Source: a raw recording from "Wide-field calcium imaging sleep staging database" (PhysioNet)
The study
A collection of widefield GCaMP recordings from 12 mice, taken at 16.81 Hz, with each 10 s epoch scored by the authors as wake, NREM sleep, REM sleep or artefact.

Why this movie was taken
It is one recording of many, from mouse Ms2. The minute was picked to hold a change of state if there was one, not for what the images show, so it may be uneventful. The authors scored the first three 10 s epochs (0-30 s) as NREM and the last three (30-60 s) as REM. One panel shows the whole dorsal cortex, front apparently up, as processed by the authors. Grey level reports GCaMP calcium signal: mid-grey is baseline, white +1.1%, black -1.1%; black outside the brain is mask. The whole-brain mean appears to have been removed, so shared slow waves are hidden and regions can look opposed. Single cells are not resolved. The 504 frames cover 0-60 s, each the mean of 2 original frames (about 0.12 s per frame). Images are enlarged 4-fold; contrast is fixed within the movie but differs between movies. Scale and genotype details are not given, and no stimulus is mentioned.
Question the movie can be used to ask: does the spatial pattern or timing of cortical calcium activity differ between the epochs scored NREM and REM, and if so, where and when?

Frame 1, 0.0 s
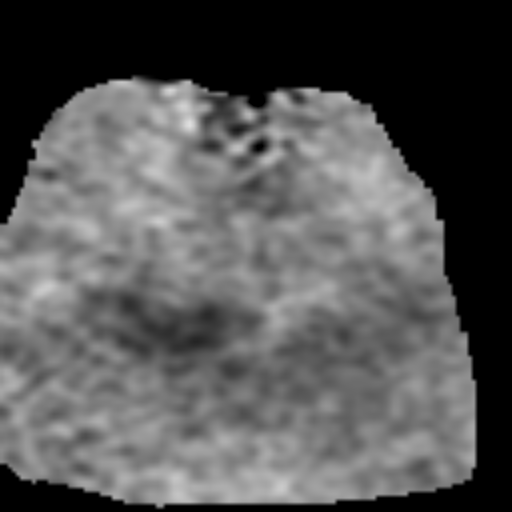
The dorsal cortex of both hemispheres is in an epoch scored NREM, and its activity at this instant is uneven. Populations in the posterior-medial cortex, probably parietal and retrosplenial, sit below the brain-wide mean, most strongly in one hemisphere and more weakly and diffusely in the other. Frontal and lateral territories, probably motor and somatosensory, lie slightly above it. Because the shared signal appears to have been removed, this could be a local pause in firing or simply less activation than elsewhere.

GCaMP brightens when calcium enters spiking neurons, so each patch sums many cells and their processes, not single neurons. In NREM, thalamocortical and recurrent cortical circuits are known to alternate between depolarised up states and silent down states, often as travelling slow waves. In REM, cholinergic drive from the brainstem and basal forebrain largely suppresses that alternation, and activity becomes more regional, with retrosplenial cortex often engaged in mice. The recording asks whether cortical patterns or their timing change as the scoring passes from NREM to REM at 30 s.

The sharp speckle at the frontal midline probably reflects vessels or poor signal there rather than neural activity. One frame cannot show whether the posterior dip is travelling, or identify the sleep state.

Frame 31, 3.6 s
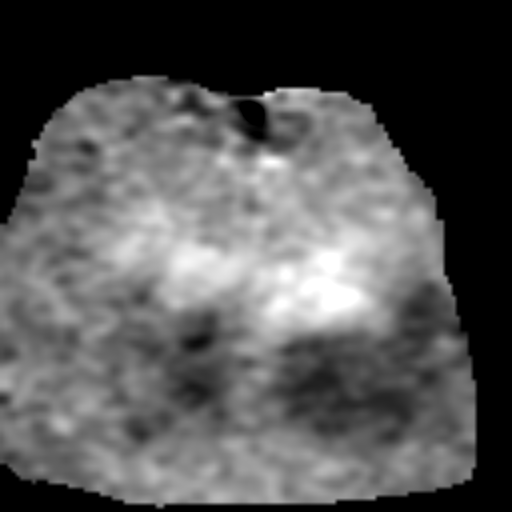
Neurons on both sides of the midline in mid-cortex, probably medial somatosensory (limb and trunk) and adjoining motor areas, have become strongly active together relative to the rest of the cortex. Frontal, probably motor, populations led: they rose on both sides from about 1.9 s, peaked near 2.4 s and were back near the mean by 3.2 s. A weak mid-cortical excess was already building from about 1.2 s in the hemisphere opposite the original dip, but the large bilateral rise came only within the last 0.6 s and is still stronger on that side. Such a fast, near-mirror rise fits a local up state recruited through callosal and shared thalamocortical connections, perhaps after a frontal lead, though these frames cannot separate those routes.

The posterior dip did not sweep across the cortex. It persisted, became clearly two-sided by 2.4 s, and now meets the active zone at a sharp border. Part of this contrast may come from removal of the mean, so posterior neurons need not be silent.

The midline strip stayed nearer baseline than its flanks, so the dip is probably more parietal and visual than retrosplenial, contrary to my first note.

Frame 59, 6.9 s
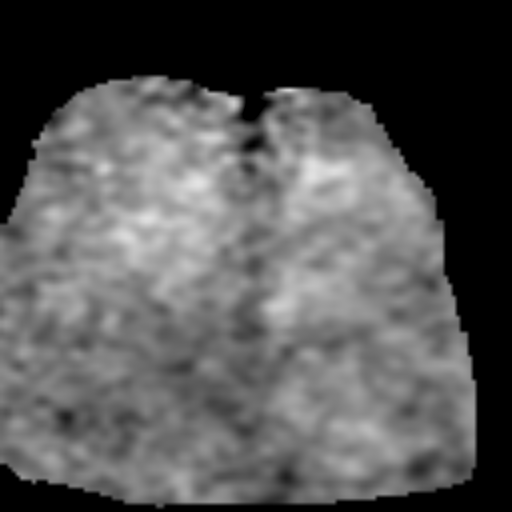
The medial sensorimotor populations fired a second, sustained burst and then dropped back abruptly. Their first activation waned from about 4.5 s to half its peak without ending. From 5.4 s they surged again in the same place, stronger in the same hemisphere with a weaker partner across the midline, and stayed clearly raised until 6.8 s, when motor cortex ahead joined on both sides. Most of the excess was then lost within about 0.2 s. Two peaks roughly 2 s apart, without a travelling front, fit a local network repeatedly entering up states during NREM. Recurrent excitation probably ignites each one, and adaptation and inhibition probably end it, though neither is measured here. The final drop is faster than GCaMP usually decays, so movement or blood signal probably sharpened it.

The posterior dip largely faded within about 0.3 s around 5.2 s in the more active hemisphere, just as the second burst began, while its partner only weakened. Mean removal alone should have deepened it as the burst grew, so the earlier dip probably included a real posterior reduction.

What remains is a patchy frontal excess in both hemispheres, with the posterior cortex of the less active hemisphere slightly low.

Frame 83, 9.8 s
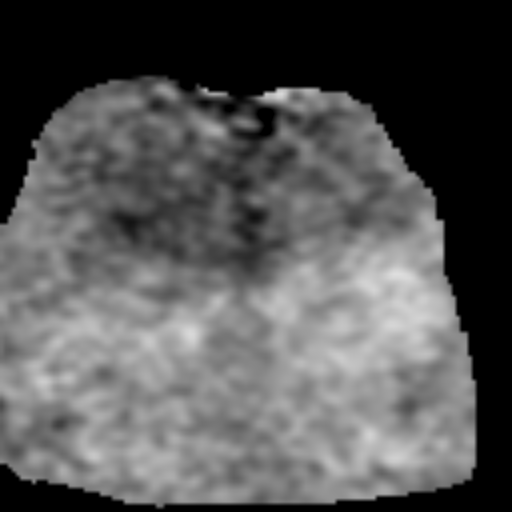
Cortical populations took turns: frontal areas were most active first, the mid-cortex fired next, and frontal cortex then fell below the brain-wide mean. Frontal, probably motor, neurons rose strongly on both sides by 7.4 s and dipped at 7.9 s, but were raised again at 8.0 to 8.1 s. As they faded, somatosensory populations ignited from 8.3 s and peaked around 8.9 s, again with the stronger response in the same hemisphere, and declined over the next second. This third burst supports recurring local up states in NREM. The hand-over took only about 0.2 s, with no real lull, so a front-to-back spread, as described for slow waves in other recordings, is plausible; separate ignitions in turn would look similar.

Paired posterolateral, probably visual, areas were already low by about 8.1 s, before the ignition, deepened with the burst and stayed low at 9.3 s. Mean removal can exaggerate such dips as the burst grows but does not readily explain their earlier onset.

The final frontal drop, from about 9.5 s and deeper in the less active hemisphere, is probably a local down state; the diffuse posterior excess may be partly its mean-removal counterpart.

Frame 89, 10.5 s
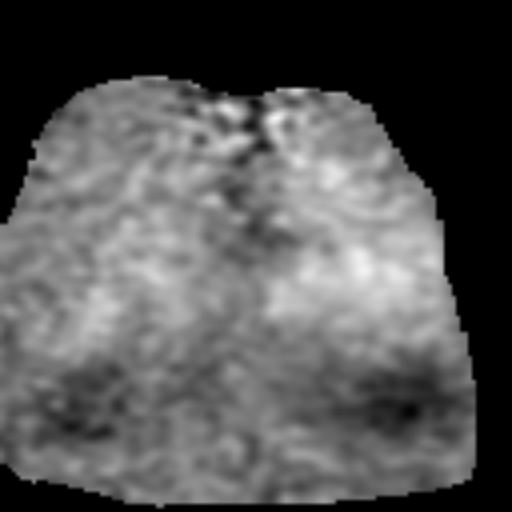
Sensorimotor cortex is entering a fourth burst while the visual areas on both sides fall out of step with it. Frontal neurons first recovered from their dip, reaching the mean by about 10.1 s in the more active hemisphere and slightly later in the other. Somatosensory populations there had kept a modest excess, then strengthened sharply from 10.4 s together with the frontal cortex ahead of them, with a weaker partner across the midline. This comes about 1.6 s after the third peak, so the network is probably re-igniting once adaptation wears off.

The posterolateral, probably visual, dip never fully cleared in the more active hemisphere and was already distinct at 10.3 s, just before the surge. Its partner had recovered to slightly above the mean around 10.0 s, was only faint at 10.3 s, and fell with the surge from 10.4 s. Mean removal following the burst could therefore explain some of the weaker-side dip, but not the first onset. Visual neurons are probably entering a local down state, with calcium decaying after firing drops; the near-simultaneous timing does not show whether sensorimotor activity suppresses them. The posterior excess of the last note has gone.

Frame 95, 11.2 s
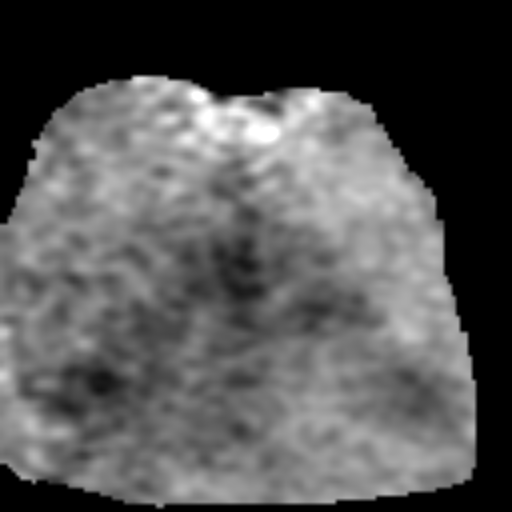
The fourth sensorimotor burst ended unevenly: medial mid-cortex dropped out on both sides while lateral somatosensory neurons in the more active hemisphere stayed modestly above the mean. Somatosensory excess held until about 10.7 s, then waned as frontal, probably motor, cortex ahead of it became relatively stronger around 10.9 to 11.0 s. This forward shift reverses the order around the third burst, so these activations follow no fixed front-to-back route.

Between 11.1 and 11.2 s medial sensorimotor populations fell below the mean, including part of the territory that had just burst. They are probably entering a local down state, although so abrupt a fall, as the frontal edge flares, could include movement or vessel signal.

The visual dips also separated: the one in the more active hemisphere eased from about 10.7 s, while its partner deepened until about 11.0 s and persists. Paired visual areas can therefore recover independently, probably through local circuit differences.

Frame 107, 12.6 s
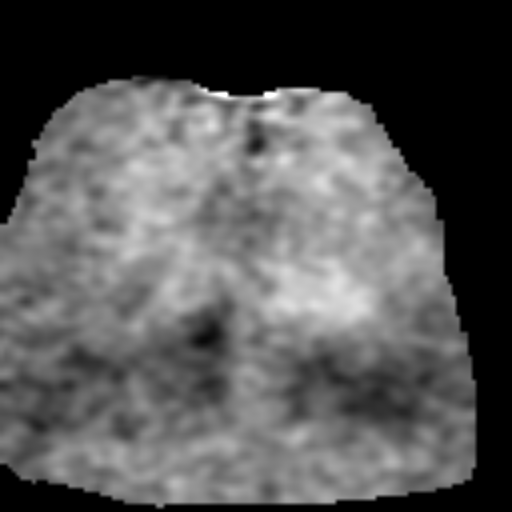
Sensorimotor cortex is entering a fifth burst, about 2 s after the fourth, which fits repeated local up states in NREM. The flank of the medial dip in the more active hemisphere largely recovered by 11.5 s. Its midline core lasted until 11.7 s beside the frontal flare, so that core may be partly vascular.

Frontal, probably motor, populations rose on both sides by 11.9 s. Somatosensory neurons followed from 12.4 s, again strongest in the same hemisphere with a weaker partner across the midline. Unlike the third burst, there was no frontal lull between, so front-to-back recruitment is plausible here, though separate ignitions would look similar.

A posterior band, probably parietal and visual cortex, fell below the mean by 11.9 s and deepened by 12.2 s, again ahead of the somatosensory surge. It eased at 12.4 s, then deepened. These neurons are probably in a local down state, although the frontal rise could contribute through mean removal. Retrosplenial cortex at the midline stayed nearer the mean.

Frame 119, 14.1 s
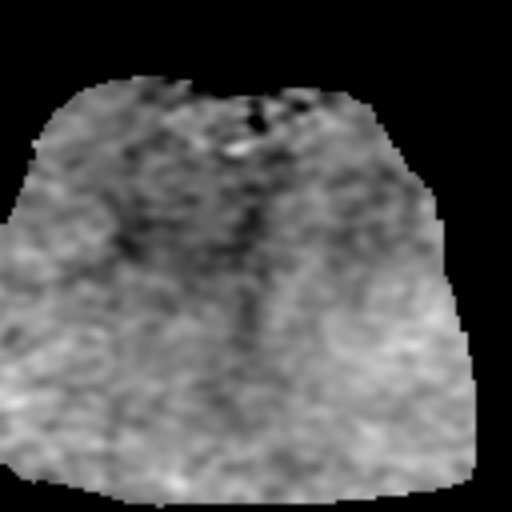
The fifth sensorimotor burst outlasted the earlier third and fourth ones, until the final frame abruptly shows the opposite pattern, with frontal and medial sensorimotor cortex low and posterior and lateral cortex high. Somatosensory neurons in the more active hemisphere stayed above the mean until 13.9 s. Around 13.1 s the excess reached forward into motor cortex of the same hemisphere, while the weaker partner across the midline had largely faded by 13.4 s. Local recurrent excitation can therefore probably sustain an up state without a matching callosal partner.

The posterior dips shrank from their lateral ends, leaving a medial, probably parietal, pair by 13.6 to 13.8 s that was still present at 13.9 s.

The reversal at 14.1 s formed within about 0.1 s and involved both hemispheres and nearly every region at once. GCaMP in neurons that had just been active usually decays more slowly than this, so movement, pulse-related blood signal or a processing effect is more likely than a true frontal down state with posterior reactivation. The narrow dark midline strip is probably partly vascular.

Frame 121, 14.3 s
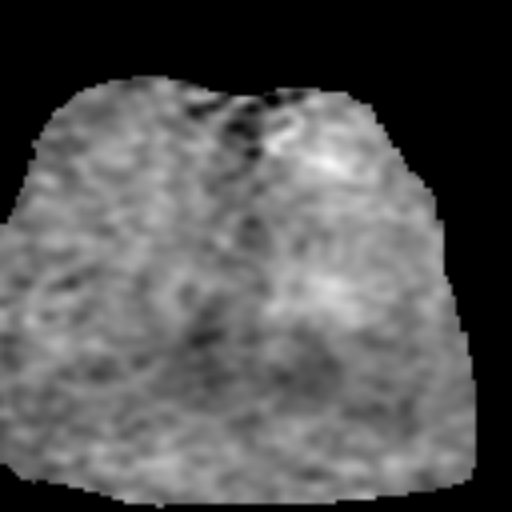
Sensorimotor cortex in the more active hemisphere is still in the raised state of the fifth burst. Within one frame of the reversal at 14.1 s, its medial somatosensory and motor populations stood above the brain-wide mean again up to a sharp edge at the midline, at nearly the same level as at 13.9 s, while the opposite frontal cortex returned to about the mean. By 14.3 s the excess was strongest in two foci, medial somatosensory and frontal motor cortex. So quick and complete a return means that the burst probably never ended: the opposite pattern lasted only about 0.1 s and was more likely movement, blood signal or processing than a frontal down state. The one-sided persistence still supports local recurrent circuits, with weak callosal recruitment at most.

Paired medial, probably parietal, dips were also back at 14.3 s, close to their depth before the reversal. They are best read as the same quiet populations, not as a new posterior decline following the sensorimotor rise.

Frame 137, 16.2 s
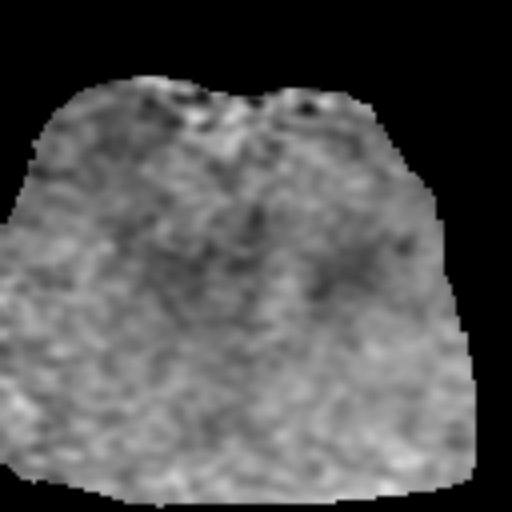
The hemisphere that had been weaker took over the activation, and then sensorimotor populations on both sides fell quiet together. After a one-frame collapse at 14.4 s, too brief to be a convincing down state, the medial somatosensory focus in the usually stronger hemisphere peaked at 14.6 s, was still present at 14.9 s and had faded by 15.0 s; its frontal motor focus was lost by 14.7 s. From 14.9 to 15.6 s the opposite hemisphere held a broad but modest excess, centred further forward and more lateral than a mirror image of that focus. This is probably a separate local up state in motor and anterior somatosensory cortex rather than a callosal copy, so the hemispheric bias in my earlier notes is a tendency, not a rule.

Posterior dips joined into a band by 14.9 s, then shrank to one posterolateral, probably visual, patch by 15.9 s, which has now recovered.

By 16.2 s near-mirror sensorimotor dips had appeared within about 0.3 s, with frontal cortex low mainly in the weaker hemisphere. Simple subtraction of the mean would not produce such focal dips, so they are probably a brief shared down state, although processing with uneven regional weights could contribute.

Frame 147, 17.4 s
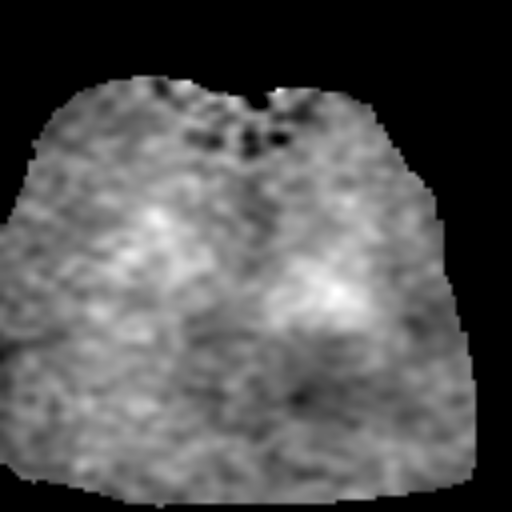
Sensorimotor cortex on both sides has ignited again, about 2.5 s after the last peak, this time after a frontal lead. The shared sensorimotor dips lasted only briefly: by 16.5 to 16.6 s the low zone lay further back, probably in parietal cortex, while frontal motor populations rose, first and more strongly in the usually dominant hemisphere. This fits a down state followed by activity spreading front to back. However, the frontal excess lapsed at 16.8 s, when medial cortex fell low, and returned at 17.1 s, so two separate frontal activations are as likely. The lapse is fast enough that movement or blood signal may contribute.

By 17.2 s the frontal excess was fading, and a weak somatosensory band was forming just ahead of the parietal dip. By 17.4 s it had grown into a strong medial focus, with a weaker partner across the midline centred further forward, which argues against a simple callosal copy.

The parietal dip switched sides, from deeper in the weaker hemisphere to deeper behind the stronger burst, and it preceded that burst.

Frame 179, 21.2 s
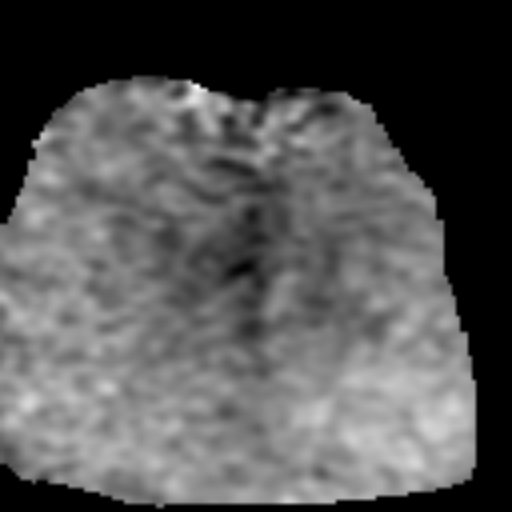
Medial sensorimotor populations in the dominant hemisphere held a raised state for more than 3 s, then gave way to posterior cortex. The sharp activation at 17.4 s fell back within about 0.2 s and the excess stayed weak until about 18.1 s. It then built up in an uneven plateau, reached forward into motor cortex at 19.3 s, peaked at 19.9 s and stayed high until about 20.5 s. The partner across the midline was weak for most of this time but joined the 19.9 s peak strongly, its highest level so far; the dominant side did not exceed its earlier peaks at 5.8 and 8.9 s. Local recurrent excitation probably sustains one side, with both recruited only when callosal or thalamic drive is strong. Bands along the frontal edge from 19.8 to 20.3 s indicate movement, which may inflate the bilateral peak.

Parietal dips persisted through 18.7 s, then deepened at the peak mainly behind the dominant focus, extending into visual cortex, and lifted by about 20.3 s.

The sensorimotor excess declined from 20.6 s. By 21.2 s this cortex was low and the dominant hemisphere's posterolateral, probably visual, cortex high. This fits a sensorimotor down state with posterior reactivation, although mean removal may add to the contrast and the streaky midline core is probably vessel or movement signal.

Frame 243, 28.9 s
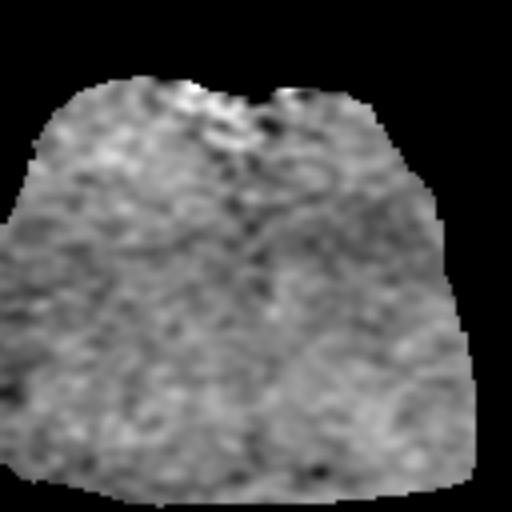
The balance between regions has reversed: posterior cortex now tends to lead and sensorimotor cortex to lag, and no sustained sensorimotor burst occurs between 21.2 and 28.9 s. The medial sensorimotor dip came in episodes. It was deep mainly in the dominant hemisphere at 21.7 to 21.9 s, lapsed at 22.4 s and returned briefly at 22.5 s and around 23.3 s. From 24.5 to 25.1 s a broad dip covered motor and somatosensory territory in both hemispheres while parietal and visual populations stood high. After a weaker second the same opposition returned from about 26.1 to 27.4 s, with a one-frame extreme at 27.1 s that is too abrupt to be GCaMP alone. It was mostly gone by 27.6 s, followed by smaller medial sensorimotor dips, leaving a faint one on the dominant side at 28.9 s.

In other mice NREM cortex alternates between this occipital-high, sensorimotor-low pattern and its opposite, and the first becomes commoner over the 20 s before REM [PMC9653484]. Circuits may therefore be shifting before the scored boundary. Sensorimotor down states within continuing NREM are equally possible, and mean removal exaggerates the opposition. Midline retrosplenial cortex did not stand out.

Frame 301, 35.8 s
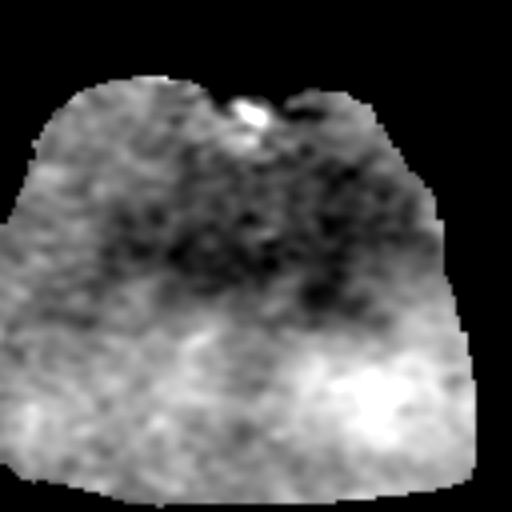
Visual cortex in the dominant hemisphere has become strongly active while sensorimotor cortex on both sides has fallen far below the brain-wide mean. The change was stepwise: regional contrast stayed weak to 30.7 s; then a small medial sensorimotor excess in the dominant hemisphere, with interruptions, revived a weak version of the earlier NREM arrangement from about 31.0 to 32.3 s, with a posterolateral dip by 31.9 s. From 33.3 to 34.1 s sensorimotor cortex fell as visual cortex rose on both sides, and both eased by 34.6 s. From 34.8 s the dominant visual area rose again and stayed high for about a second, with one dip at 35.2 s, before the present peak.

Mean removal may exaggerate the opposition, but does not readily create a one-sided visual focus held for a second, so those neurons probably did raise their firing. Pontine waves are followed by occipital activation in mouse REM [PMC9653484], a plausible cause that is not measured here. A strong NREM-like event remains possible, and the midline frontal flare suggests movement or vessel signal in the last frame.

The pattern resembles that at 25.0 s, so it did not begin at the scored boundary. Midline retrosplenial cortex still does not lead.

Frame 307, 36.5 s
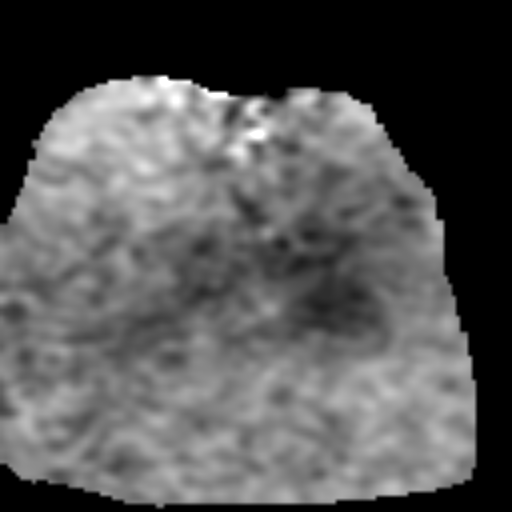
The opposition between visual and sensorimotor cortex is breaking down, and motor cortex in the weaker hemisphere is becoming relatively active. The pattern did not decay smoothly. The visual focus and much of the sensorimotor dip weakened within about 0.1 s, then the dip deepened again by 36.3 s, mostly in the dominant hemisphere, while the visual excess stayed moderate. By 36.4 s visual populations were near the mean.

GCaMP usually decays more slowly than that first drop, so the extreme contrast I attributed to visual firing at 35.8 s was probably partly inflated by movement or blood signal. Persistence of the weaker focus until 36.3 s still favours some real visual activity.

Frontal motor populations in the weaker hemisphere now stand above the mean, while a medial somatosensory-parietal dip lingers in the dominant one. Sensorimotor neurons are probably recovering unevenly, front first, though mean removal may lift the frontal excess. Such brief, regional changes suit REM but do not by themselves separate it from NREM.

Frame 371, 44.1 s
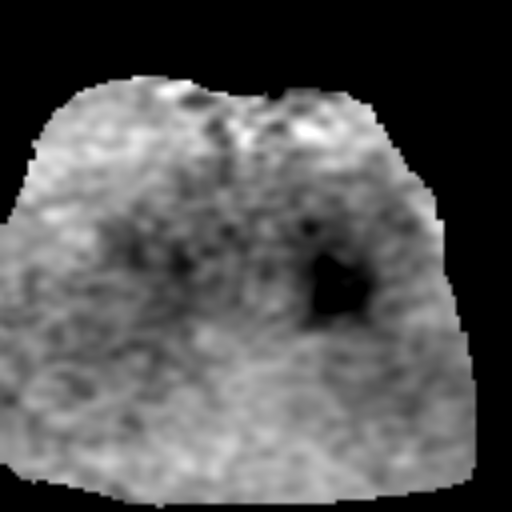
Medial somatosensory-parietal cortex in the dominant hemisphere is settling into a deep, focal low while the relatively active areas shift from visual to frontal and posterior-medial cortex. Visual populations in that hemisphere stayed raised from 36.6 to 38.0 s, with a surge at 37.8 s against a broad bilateral sensorimotor dip, so the opposition I described as breaking down had only paused. Regional contrast nearly vanished around 38.6 s. From 39.2 s the compact low persisted in the dominant hemisphere, easing only partly around 40.5 to 41.9 s and deepening from 42.4 to 44.1 s, with a weaker partner across the midline. Visual excess faded after about 39.5 s.

Frontal, probably motor, populations rose on both sides from about 41.9 s. By 44.1 s posterior-medial cortex, including probable retrosplenial territory, is modestly high, while the formerly active visual area is slightly below the mean. Retrosplenial engagement would fit REM, but this excess is broad and mean removal may contribute.

Mean removal does not readily create so compact a low. Those neurons probably fire less, but blood volume rises strongly in mouse REM and arterioles dilate over tens of seconds [PMC7758068], so residual haemoglobin absorption could also darken this lasting spot. No sensorimotor burst occurs in this interval.

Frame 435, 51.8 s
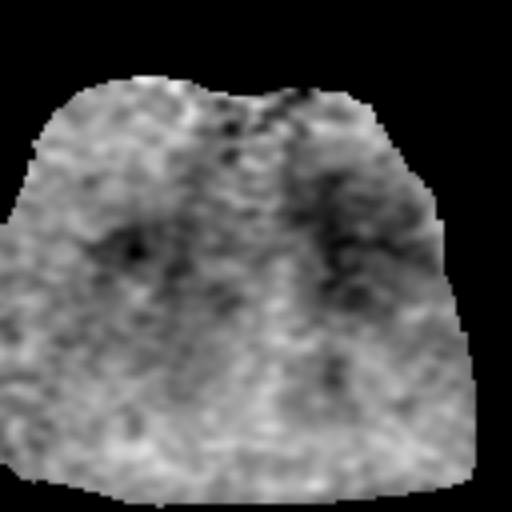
Sensorimotor cortex stays relatively quiet in this REM-scored stretch, but the quiet territory keeps shifting. The compact medial low in the dominant hemisphere weakened from about 44.6 s and was lost by 46.6 s, while a milder dip held further forward and lateral. For about 0.5 s, to 47.0 s, both hemispheres stood only slightly below the mean. Near-mirror somatosensory lows then returned within about 0.4 s, the compact focus among them, and persisted to 49.5 s, while frontal motor cortex rose on both sides from about 48.9 s. A broader bilateral dip followed around 50.4 s. Now the low reaches forward into motor and lateral somatosensory cortex of the dominant hemisphere, with a small partner opposite.

The lows' return within 0.4 s weakens a purely haemoglobin explanation, since blood volume usually changes over seconds; the slower fade and lasting offset could still include it. Local firing probably varies on each side, though movement could contribute.

No sensorimotor burst occurs: this cortex never rises above the mean here, whereas its NREM bursts recurred every 2 to 3 s. Posterior-medial cortex, including a probable retrosplenial strip that strengthens after 50.8 s, is modestly high, compatible with REM, but mean removal may contribute.

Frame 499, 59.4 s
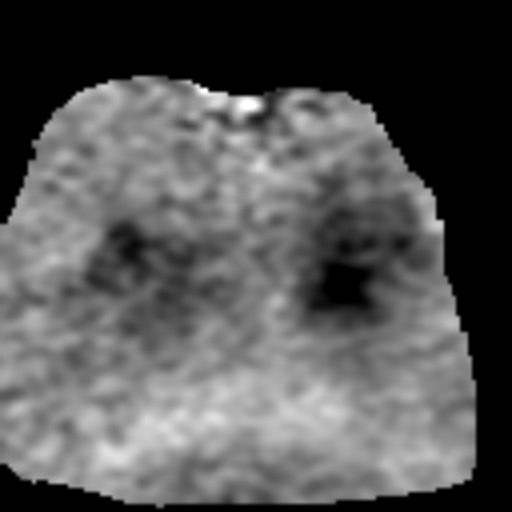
Sensorimotor cortex on both sides remains below the mean, with lows that shift between hemispheres while posterior cortex stays relatively active. The lows were deep at 52.3 s, eased for about half a second to 53.1 s, and deepened again to 54.8 s against a parietal-visual and probable retrosplenial excess. From 55.6 to 57.2 s the usually weaker hemisphere was the lower one. Both sides then eased, most on the weaker side, and nearly cleared only for a single frame at 58.1 s. By 59.4 s the compact medial somatosensory-parietal low had returned to full depth in the dominant hemisphere, with a milder partner and a moderate posterior band. Visual excess fell after 57.4 s, but the probable retrosplenial strip stayed raised throughout.

The same territory that burst during NREM is therefore now persistently below the mean, fluctuating without bursting. Occipital and retrosplenial activation with low sensorimotor activity is the dominant pattern of REM in other mice [PMC9653484], so reduced drive under REM is a plausible cause, though mean removal exaggerates the opposition and blood signal could deepen it. The dark rear margin, smooth and lasting about 4 s around 55 s, is probably vascular or movement-related. The reversal preceded 30 s, so the state boundary is not sharp here.

